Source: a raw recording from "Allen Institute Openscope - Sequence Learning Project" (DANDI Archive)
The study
Head-fixed mice on a running wheel passively watch three 2 s greyscale natural movie clips (A, B, C) while two-photon microscopy images four visual cortical areas at two depths each. Training sessions repeat A-B-C for 50 min, then give 20 min of random order. The study asks whether cortical neurons come to predict a learned sequence, and whether this is common to several areas.

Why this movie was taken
It is one of many recordings in the collection, not chosen for its content, so it may be uneventful. It is from the random-order part (clips and grey screen), 62 min into a session, after 500 A-B-C repeats; two earlier training sessions are on record. Awake female mouse 703102, 141 days old, Cux2-CreERT2;Camk2a-tTA;Ai93: GCaMP6f in upper-layer excitatory neurons brightens when a cell fires. Single plane, lateromedial visual cortex (LM), 155 µm deep. Left: fluorescence; right: dF/F against each pixel's median in this clip, 0 to +48%; flickering speckle is noise. 142 frames over 59.32 s, about 0.42 s apart, each averaging 4 raw frames; motion-corrected, cropped, smoothed; 1.19 µm per pixel. Onsets (s), 2 s each: A 12.8, 22.8, 28.8, 44.8, 46.8, 50.8, 58.8; B 2.8, 8.8, 30.8, 38.8, 40.8, 52.8, 56.8; C 4.8, 14.8, 26.8, 34.8, 36.8, 48.8; otherwise grey. Running speed about zero throughout.

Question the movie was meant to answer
Does activity in this field change during the clip, in which cells, and does it bear any relation to the stimuli?

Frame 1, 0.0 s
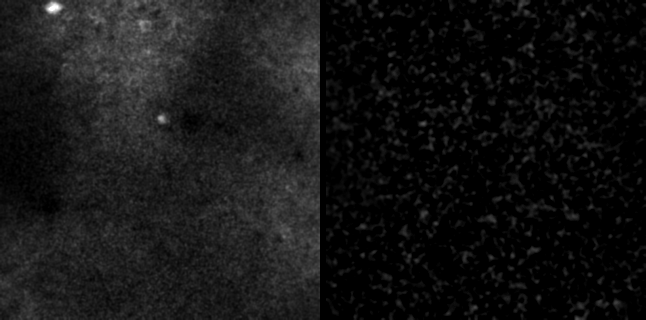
The tissue is upper layer 2/3 of LM, a higher visual area that gets strong input from V1. Its Cux2-lineage excitatory neurons carry GCaMP6f, which brightens when spikes open calcium channels, rising within tens to hundreds of milliseconds and decaying over several hundred. A brief burst should therefore last one or a few of these 0.42 s frames, and a single spike could be lost in noise. In other work, such neurons fire sparsely, each preferring particular features or moments of a natural movie. After 500 A-B-C repeats, random order tests whether responses follow the clip itself or the order the circuit has learned to expect.

At this moment the mouse is still, viewing grey, with clip B 2.8 s away, and the local population looks quiet: dF/F holds only scattered speckle, with no soma-sized patch standing out. The diffuse baseline glow comes mostly from densely packed labelled dendrites and axons, and few cell bodies are resolved. The darker bands and pits are probably blood vessels or their shadows. Two compact bodies, one at the field's edge and one near its centre, are bright in raw fluorescence but not in dF/F, so they are near their usual level rather than transiently active. They could be calcium-loaded or heavily expressing neurons, or autofluorescent material.

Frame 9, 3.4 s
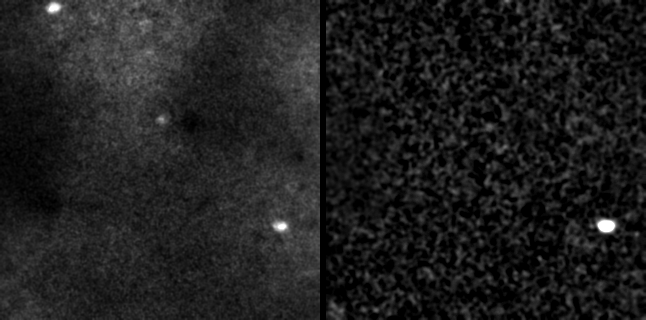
One layer 2/3 neuron, near the field's edge and far from the two persistently bright bodies, has begun firing as clip B starts. Its soma, still silent at 2.5 s, reaches the +48% dF/F ceiling by 2.9 s and more than doubles its raw fluorescence rise by 3.4 s. GCaMP6f calcium that keeps building over about half a second suggests a burst or sustained spiking rather than one spike.

The timing fits visual drive from clip B, but the rise falls somewhere between the 2.5 and 2.9 s samples, so a spontaneous burst beginning just before onset is possible. One trial cannot show preference for B, nor separate it from a general response to grey ending.

No other soma joins in, consistent with sparse coding; under grey, only one small soma had flickered, at 1.3 s. The field-wide rise at 3.4 s also brightens the dark vessel shadow, about half as much as the bright tissue, so screen light reaching the detector may be mixed with any neuropil rise.

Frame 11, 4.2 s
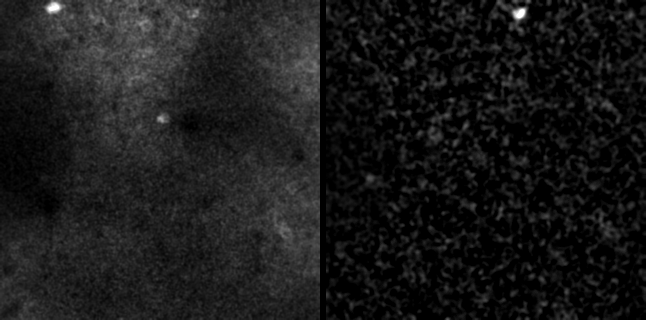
The first neuron has stopped its burst and a second has started, so two layer 2/3 cells far apart in LM have fired in turn within a single clip B. The first soma, at the dF/F ceiling at 3.4 s, is much dimmer at 3.8 s and back near baseline by 4.2 s. That fast fall fits GCaMP6f calcium clearance after spiking largely ended around 3.4 s, so its drive was brief although the clip was still playing. The second soma, across the field, rises weakly at 3.8 s and strongly by 4.2 s, about 1 to 1.4 s into B.

Such a handover would be expected if each cell is tuned to a different moment of the movie, but two unrelated spontaneous bursts could look the same. Repeats of B, with the same order and delays, would separate these.

Field-wide dF/F stays high at 3.8 s and has only partly fallen at 4.2 s, so it outlasts the first burst. As the vessel shadow had brightened too, this is weak evidence for neuropil input.

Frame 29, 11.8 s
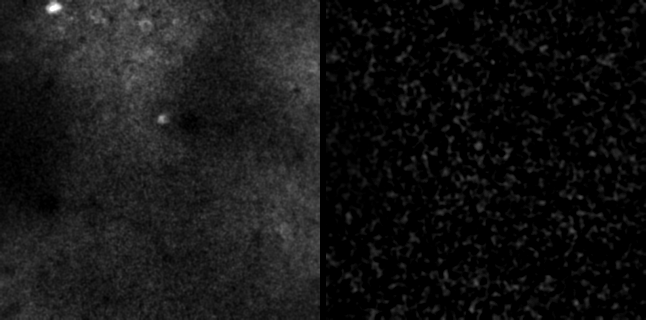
LM answers its first clip C with a strong burst in one neuron, then gives a weaker version of its two-cell handover in the second B. The C responder, between the two persistently bright bodies, is silent at 5.5 s, saturates dF/F at 5.9 s, 1.1 s into C, has lost over half that rise by 6.3 s and is near baseline at 6.7 s. Another soma is active at 6.3 s as it fades. This C followed B, the learned order, so content and expectation cannot yet be separated.

In the second B, the first edge neuron rises weakly at 9.3 s, 0.5 s in, and the second neuron moderately at 10.1 s, 1.3 s in. The order and delays match the first B, so clip-locked drive becomes more likely, with gain that varies between trials. A third, different edge soma follows at 10.5 s. One further soma fires at 5.0 s and again at 10.9 s, about 2.1 s after each B began, so it probably responds to the end of B whether C or grey comes next. By 11.8 s, no soma is clearly active.

The field-wide rise at 9.3 s brightens the vessel shadow about two-thirds as much as bright tissue, so screen light probably contributes, although a neuropil volley is not excluded.

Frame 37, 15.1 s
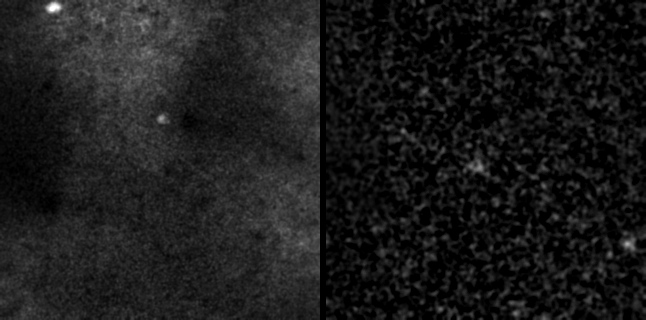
LM answers clip A with scattered, very brief firing that passes between cells. One edge soma is already active under grey at 12.2 s, so not every transient here is stimulus-driven. At 13.0 s, 0.2 s into A, two other small bodies are bright; both fade by 13.5 s, when one elsewhere and a neighbouring pair are active instead. Only the first of these leaves a faint remnant at 13.9 s, and by 14.7 s the field is quiet. Such short transients suggest a few spikes per cell, perhaps at each cell's preferred moment in A, though chance bursts are not excluded.

At 15.1 s, 0.3 s into C, a central patch and an edge soma are active. The edge soma was also weakly active early in the first C, so it may mark C's opening moments.

Diffuse dF/F rises at 13.0 s, falls within one sample although A continues, and rises again at 15.1 s. The fall in A is nearly as large in the dark vessel shadow as in bright tissue, so it probably reflects screen light reaching the detector rather than neuropil. The rise at C should therefore not be read as surprise.

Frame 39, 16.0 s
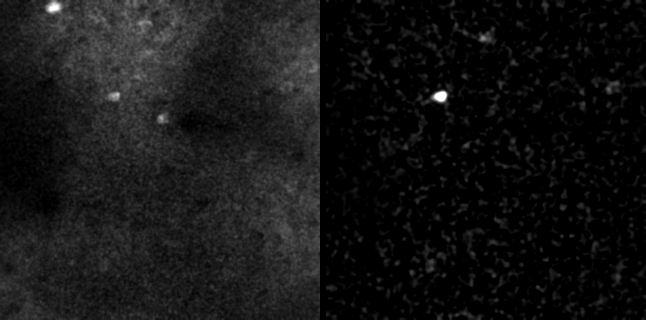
The strong C neuron of LM bursts again midway through clip C, while several weaker responders fade. Its soma, between the two persistently bright bodies, rises faintly at 15.6 s, 0.8 s into C, and reaches the dF/F ceiling by 16.0 s. It also becomes distinct in raw fluorescence, so this is a large calcium rise, probably from many closely spaced spikes.

The same soma saturated 1.1 s into the first C, at 5.9 s, so two C's have now driven it at nearly the same moment, and the two bursts are of broadly similar size at this sampling. The first C followed B, as learned, and this one followed A, so the learned B-to-C step is not required. Two trials are still few.

The central patch seen at 15.1 s is gone by 15.6 s and the edge soma is nearly so, while other cells are moderately active; these then dim. One of them, an upper soma, also rose weakly beside the first C burst, so it may share the same preferred moment. This turnover fits cells driven at different moments of C, although spontaneous firing remains possible. The diffuse signal falls as the strong burst builds, so the cell is not simply following a field-wide change.

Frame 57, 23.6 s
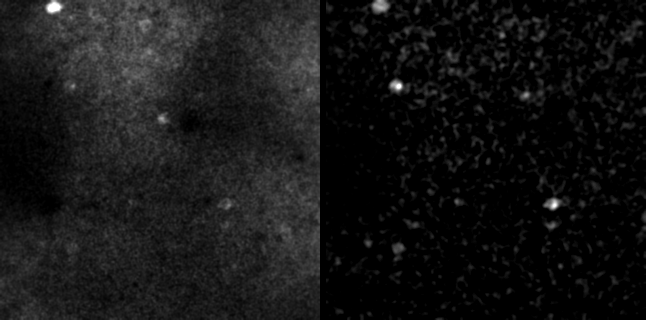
A persistently bright edge neuron becomes strongly active under grey, and LM then answers clip A with a sequence of cells. As C gives way to grey, a ringed soma fires strongly at 16.8 s with weaker patches nearer the centre, all gone by 17.2 s. The bright edge body is near its usual level until 18.9 s, then saturates dF/F by 19.4 s and peaks at about 20.2–20.6 s; a thin process near it brightens too, as expected if calcium fills its dendrites. It is therefore a neuron with high resting fluorescence, not just autofluorescent material. It dims steadily and is still fading at 23.6 s, much slower than one GCaMP6f transient, which suggests tapering bursts or poor calcium clearance. It starts well after C and declines before A, so neither clip nor running explains it.

Under grey, another soma fires at 21.0 s, and the upper soma that joined the C bursts fires at 21.9 s, so its drive is not only visual.

At 23.1 s, 0.3 s into A, an edge soma and two lower neighbours are active. By 23.6 s they give way to a single soma and a neighbouring pair at the positions active at 13.5 s in the first A, also about 0.7–0.8 s in. This is a repeated clip-locked response.

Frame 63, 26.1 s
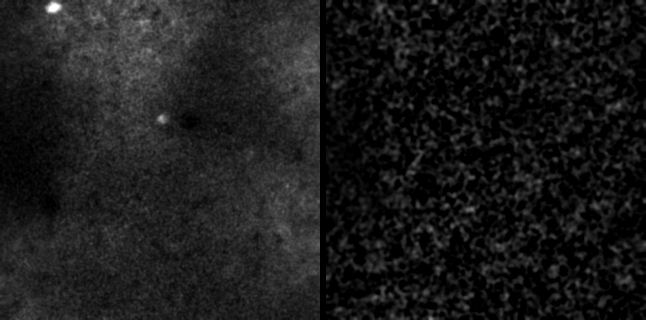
LM's response to clip A ends quickly, and its decay completes a repeat of the first A. By 24.0 s, 1.2 s into A, the neighbouring pair is nearly silent and only the single soma keeps a faint remnant, much as at 13.9 s. With the same cells active at the same delays, chance bursts explain the match poorly, though two trials are few. The persistently bright edge neuron keeps fading through A and is near its usual level by 25.2 s, as expected for slow calcium clearance rather than visual drive.

Under grey at 25.2 s, an edge soma and an elongated chain of patches become active, the chain for one frame only. The chain could be a dendrite or several adjacent cells; an offset response or spontaneous firing could drive both.

Diffuse dF/F, lowest at 24.4 s late in A, then climbs to 26.1 s under unchanging grey, with no clear soma. This rise is about twice as large in bright tissue as in the vessel shadow, so it comes at least partly from the tissue: a spontaneous neuropil fluctuation or slight axial motion is plausible, and screen light cannot explain it.

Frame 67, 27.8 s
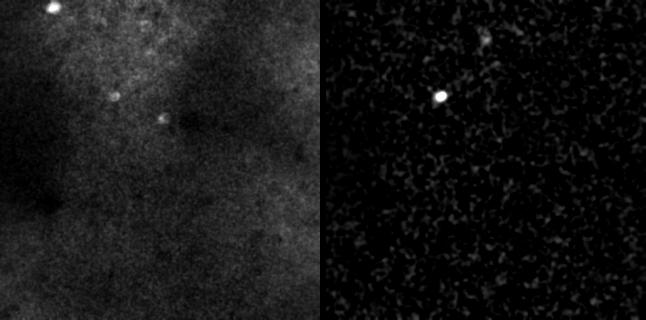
LM repeats its strongest response to clip C: the layer 2/3 neuron between the two persistently bright bodies bursts again, at the same place as at 5.9 and 16.0 s. Its soma is silent at 27.3 s, 0.5 s into C, but at the dF/F ceiling and distinct in raw fluorescence by 27.8 s, 1.0 s in. All three C's fit a sudden barrage of spikes starting about 0.6–0.9 s into the clip. This match makes chance unlikely and suggests tuning to one moment of C. The three C's followed B, A and grey, so no particular preceding clip is required, and the burst after B was not conspicuously larger or smaller.

Two other somata are moderately active at 27.3 s and gone by 27.8 s. One is central and matches the patch at 15.1 s, so it may be an early-C cell. The soma weakly active at 27.8 s is the upper one that rose with the earlier C bursts, which supports a second, weaker C cell at the same moment. Diffuse dF/F stays raised across C onset, then falls as the burst appears. That fall is three-quarters as large in the vessel shadow as in tissue, so it is partly screen light and says little about neuropil.

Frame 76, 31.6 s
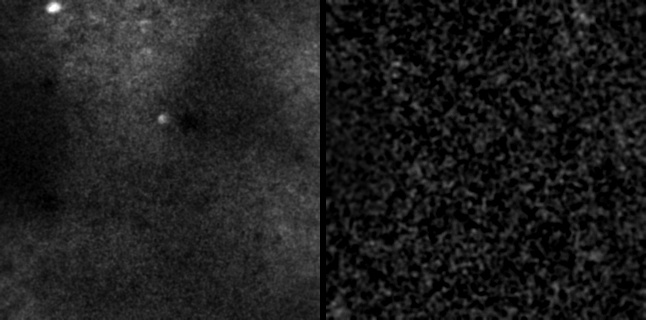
LM now runs through C, A and B in their trained order, with only weak somatic responses in A and early B. The strong C neuron is near baseline by 28.6 s, so its burst was brief again. At 29.4 s, 0.6 s into A, the larger soma of the earlier A pair fires weakly, at the same place and delay as at 13.5 and 23.6 s, and the earlier single soma is fainter still; the pair's other member is not clear. The A response is therefore repeated in three A's but is smallest here, after C as learned. One trial cannot tell whether order or chance weakened it. A different two-lobed patch is active at 30.3 s.

In B, no soma is strongly active at 31.1 or 31.6 s. The first edge neuron, strong early in the first B and weak in the second, is silent, so its response to B is unreliable.

Diffuse dF/F is low late in C at 28.6 s, up at 29.0 s, down by 29.4 s, then up again 0.3 s into B and still raised at 31.6 s. It is nearly as large in the dark vessel shadow as in bright tissue, so screen light probably explains most of it.

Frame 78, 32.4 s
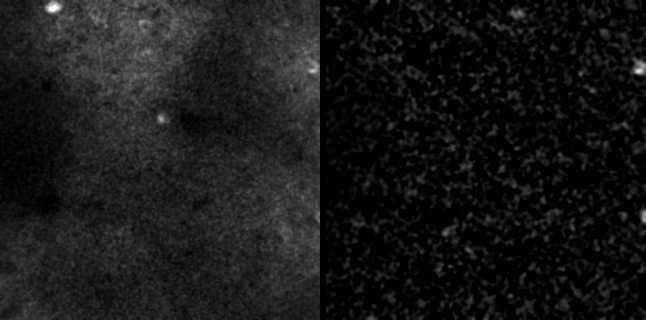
LM now answers the later part of clip B with brief firing that passes from one pair of neurons to others. Two neighbouring somata are silent at 31.6 s but active at 32.0 s, 1.2 s into B. One is strong enough to show in raw fluorescence. By 32.4 s the stronger has faded into the background and the weaker only lingers, while two widely separated somata at another edge of the field have become active. Each rise fits within one sample, so these are probably short bursts of a few spikes.

The weaker member lies exactly where the second neuron fired at 4.2 and 10.1 s, 1.3–1.4 s into the first two B's. It has therefore responded in all three B's, while its stronger partner was not evident before. This is a mid-B cell whose timing is locked to the clip and whose strength varies. The two late edge somata differ from the edge soma of 10.5 s, so the later part of the sequence is less repeatable.

The diffuse signal falls as these cells fire, so they are not following a shared rise.

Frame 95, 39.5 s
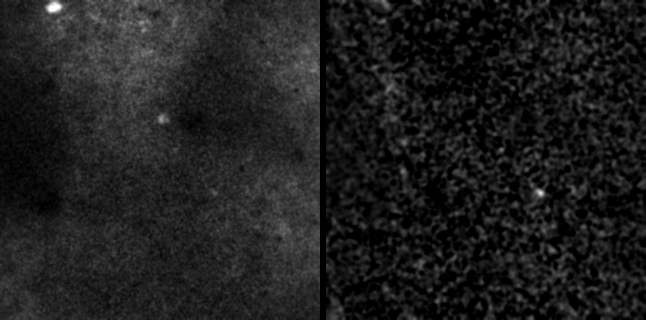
The strong C neuron now bursts in two more C presentations, five of five so far, making it the clearest clip-locked cell in this LM field. Its soma is silent at 35.3 s, at the dF/F ceiling at 35.8 and 36.2 s, and nearly dark again by 37.0 s. In the next C it is partly up at 37.4 s, 0.6 s in, at the ceiling at 37.9 s and decaying at 38.3 s. Spikes therefore start about 0.5–0.9 s into C. C has now followed B, A, grey and C itself, so the cell seems driven by C's content. The upper soma joins it both times, strongly at 37.9 s, and is a second C cell.

A central soma is strong at 35.3 s and moderate at 37.0–37.4 s, where activity was seen at 15.1 and 27.3 s. It is an early-C cell, handing over to the strong neuron. At 32.8 s, as B ended, the soma active at 5.0 and 10.9 s fired again, so it follows the end of B in all three. In the new B, one small soma is active at 39.1 s and weaker at 39.5 s.

Diffuse dF/F is raised early in both C's and in B, and low late in the C's. It changes about equally in the vessel shadow and bright tissue, so it is probably mostly screen light; this also explains a rise too prompt for calcium.

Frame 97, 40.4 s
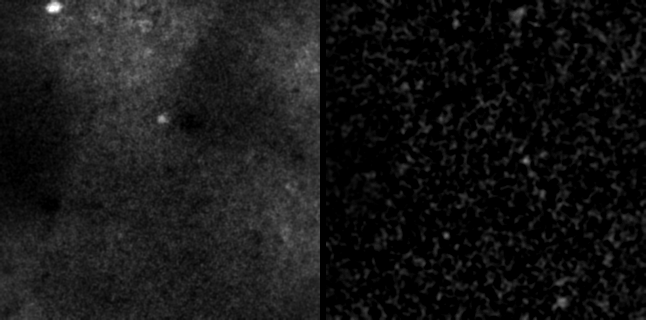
LM gives a weaker version of its mid-B response, which supports clip-locked firing. The small soma active at 39.5 s is silent by 40.0 s, when a neighbouring pair near the field's edge becomes moderately active, 1.2 s into B. By 40.4 s one of the pair is gone and the other only lingers, while a soma near the opposite edge and a small central spot are weakly active. In the previous B, a pair at the same two positions was active at the same delay, and again only the same member lingered.

That lingering member has now fired in all four B's at about 1.2–1.4 s. The edge soma at 40.4 s matches the one at 10.5 s, also 1.6–1.7 s into B, but not the edge cells of 32.4 s. The previous B followed A, whereas this one followed C and earlier ones followed grey, so the learned A-to-B order is not required. Smaller transients probably mean fewer spikes, through trial variability or adaptation.

The diffuse signal falls through this late part of B equally in the vessel shadow and bright tissue, so it probably tracks screen light rather than neuropil.

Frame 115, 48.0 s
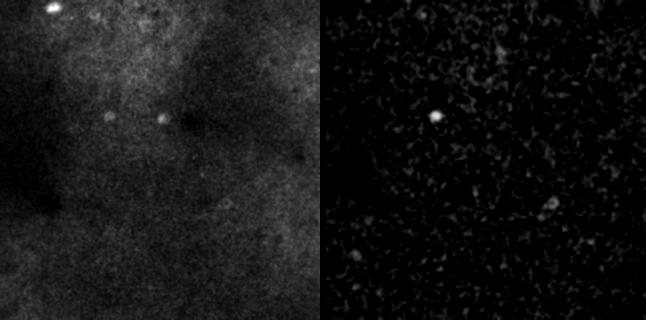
LM passes through a second B and grey into two back-to-back A's, which drive two neurons in the same order each time. In B, the early edge neuron fires at 41.2 s, the mid-B neuron weakly at 42.1 s without its partner, and the end-of-B soma at 42.9 s, as it had at 40.8 s when the preceding B ended. One of its companions touches the central bright body. Under grey, a corner neuron saturates dF/F at 44.6 s with thin processes radiating from it, as expected when calcium fills dendrites, so its burst was not started by A.

The larger soma of the earlier A pair is strong at 45.4 s, 0.6 s into the first A, silent at 46.7 s, stronger still at 47.5 s, 0.7 s into the second, and a decaying ring at 48.0 s. It has now fired in all five A's. A second neuron saturates at 46.3 s, 1.5 s into the first A, and is strong again at 48.0 s, 1.2 s into the second. It lies about 24 µm from the strong C neuron and is a separate cell, so it does not weaken that neuron's C selectivity. It was not clear in the earlier A's.

Diffuse dF/F is raised through most of B and low in A. Its rise in B is equally large in the vessel shadow, so screen light is the likely cause.

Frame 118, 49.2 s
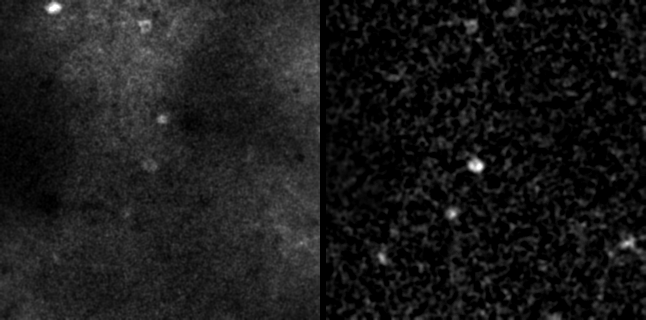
LM passes from late-A firing through a near-silent moment to a fresh set of active neurons as clip C begins. The late-A neuron builds from 48.0 s to the dF/F ceiling at 48.4 s, 1.6 s into A, then almost disappears by 48.8 s. It peaked 1.5 s into the previous A as well, so its timing is clip-locked across this pair. A lower-edge soma, also active late in the previous A, and a neighbour of the burst cell are moderately active at 48.4 s and fade with it.

By 49.2 s, 0.4 s into C, a central soma fires strongly and several scattered cells are weaker. It is the early-C cell seen at the same place 0.2–0.6 s into four earlier C's, though it was not clear in the first. One of the weaker ones, near the edge, was also active early in most earlier C's. Because C has followed A, grey and C in these cases, the early-C cell does not need the learned B-to-C order.

The diffuse signal is low at 48.4 and 48.8 s and raised at 49.2 s, in the vessel shadow as well as in tissue. Screen light probably contributes much of it, so it is not good evidence of neuropil drive at onset.

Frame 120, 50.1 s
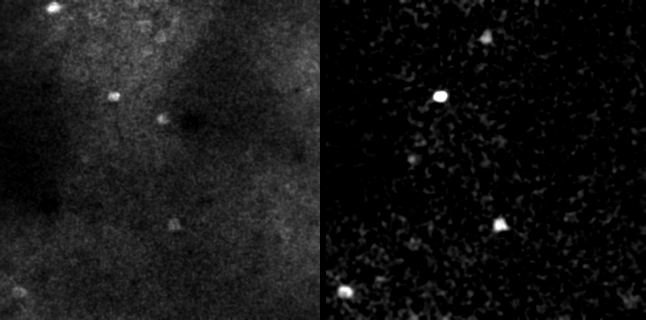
The strong C neuron bursts again in the last C of the clip, so it has now responded in all six presentations. Its soma, between the two persistently bright bodies, is silent 0.4 s into C, at the dF/F ceiling by 0.8 s and brighter still in raw fluorescence at 1.3 s, so spiking probably continued or resumed after 0.8 s. This is its largest burst. The start again falls at about 0.5–0.8 s, which points to one moment in C's content. C followed A here and B only in the first case, when the burst was of ordinary size, so learned order is neither required nor visibly helpful.

Other LM cells fire around it in turn. The central early-C soma is fading at 49.6 s and gone by 50.1 s. The upper soma, the second C cell, peaks at 49.6 s and then declines. Two widely separated somata become strongly active only at 50.1 s. One was also active 1.5 s into the first C, at 6.3 s, so it may be an unreliable late-C cell; the other, in a corner, burst earlier under grey and so is not C-specific. This relay fits tuning to successive moments of C. The diffuse signal falls meanwhile, so these cells are not following a shared rise.

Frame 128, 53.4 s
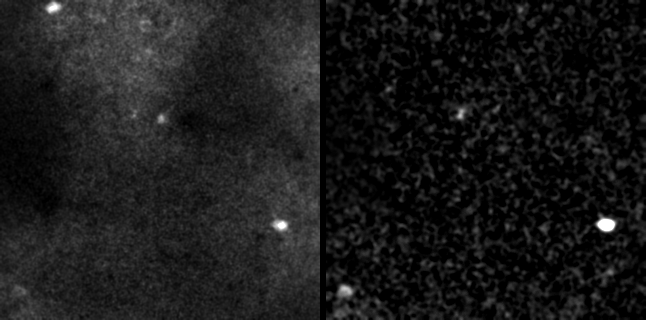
LM passes from C through a brief, sparse A response into a strong burst as B begins. The strong C neuron is fading by 50.5 s and stays silent through the rest of A, which supports its selectivity. In A, one upper soma is active at 50.9 s, 0.1 s in, as it was 0.2 s into earlier A's. The A neuron then builds from 0.5 to 0.9 s and is gone by 1.4 s, so it has fired in all six A's at the same place and delay. The single soma that joined it in the first A's does not return.

The edge neuron that opened the first B is at the dF/F ceiling 0.2 s into B and brighter still in raw fluorescence at 0.6 s, implying continued spiking. It fires in four of the six B's so far and was silent in two, so it is B-locked but unreliable. Its start falls between 52.6 and 53.0 s, which leaves little time for firing in late A, although anticipation of the learned B cannot be excluded.

The corner neuron active late in C fires again at 53.4 s, so it is not C-specific. Diffuse dF/F rises then too, in the vessel shadow as well as in tissue, so screen light probably contributes.

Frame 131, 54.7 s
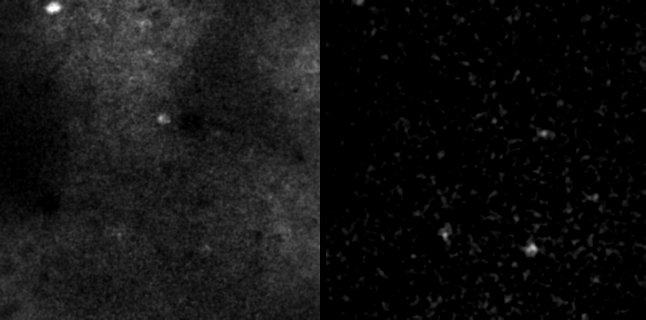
LM repeats its mid-B and late-B responses. The neighbouring pair near the field's edge is active at 53.9 s, 1.1 s into the clip, and at 54.3 s only one member remains, at least as strong as before. That member has now fired in all six B's, always about 1.1–1.5 s in, while its partner was clear only at 32.0, 40.0 and 53.9 s. The two cells probably share some drive, but one is far more reliable. These B's followed grey, A, B and C, so no particular predecessor is needed.

At 54.7 s, 1.9 s in, three scattered neurons become weakly to moderately active. The strongest is the soma that fired as each earlier B ended, at 5.0, 10.9, 32.8, 40.8 and 42.9 s, so the end of the B sequence is repeatable as well. Here it starts before the clip is over, which favours late-B content over a pure offset response.

The strong edge neuron dims sharply by 53.9 s, is faint at 54.3 s and gone by 54.7 s, as expected for calcium clearance once its early burst ended. The diffuse signal falls to a low by 54.7 s, so the newly active cells are not following a shared rise.

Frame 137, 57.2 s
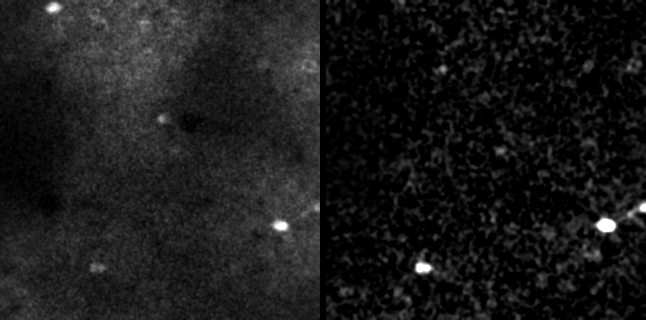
LM falls almost silent under grey, shows brief spontaneous firing, then answers B with its most conspicuous early burst of this interval. The end-of-B soma lingers at 55.1 s while two companions appear, both also active as the previous B ended; all are gone by 55.5 s. The corner neuron then fires by 56.0 s and stays active through 56.8 s, joined at 56.4 s by the upper soma that usually fires in C. Both are nearly gone by 57.2 s, so grey does not silence this circuit, and the second C cell is not exclusively visual.

At 57.2 s, 0.4 s into B, the early-B edge neuron saturates dF/F again, at the same place as at 3.4 and 53.4 s, so it responds in five of seven B's. A thin beaded process and a bright patch at the very edge brighten with it. The process could be a dendrite filling with calcium, of this cell or of a neighbour, and the patch could be a second cell: it is already faint at 56.8 s, and something there was active at 45.4 s when the edge neuron was silent. A separate lower soma is also strong. Diffuse dF/F is raised again, to a similar degree in the vessel shadow, so this is not evidence of neuropil drive.

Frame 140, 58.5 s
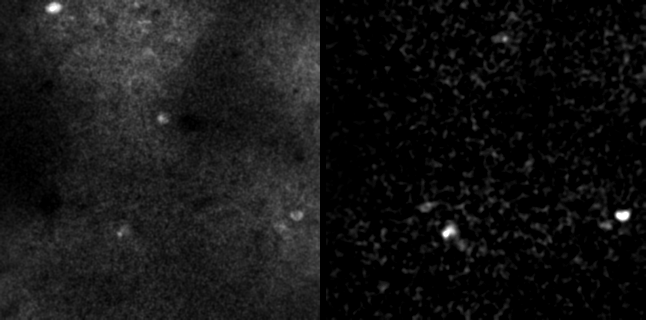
LM passes early-B activity on to another set of neurons, and the mid-B pair is almost absent: only its reliable member rises, barely above noise, at 58.1 s. The strong edge neuron is still at the dF/F ceiling 0.8 s into B but already dimmer in raw fluorescence. It keeps fading to a faint remnant by 58.5 s, so its burst probably ended soon after 57.2 s, much like the early-B burst at 53.4 s.

The thin process and edge patch are nearly gone by 57.6 s. Thin dendrites clear calcium faster than somata, but so abrupt a loss in the patch makes a second cell somewhat more likely.

At 58.1 s, 1.3 s into B, two neighbouring somata are bright, but one is the early cell decaying and only the other is newly firing. The newcomer lies in line with the thin process and had begun to brighten there at 57.2 s, so that process may be its own. It strengthens by 58.5 s, with a ringed soma in raw fluorescence, as a distant cell fires strongly. That distant cell was also weakly to moderately active late in several earlier B's, so it may be another late-B cell, now with more spikes. The diffuse signal falls again, so these cells are not following a shared rise.

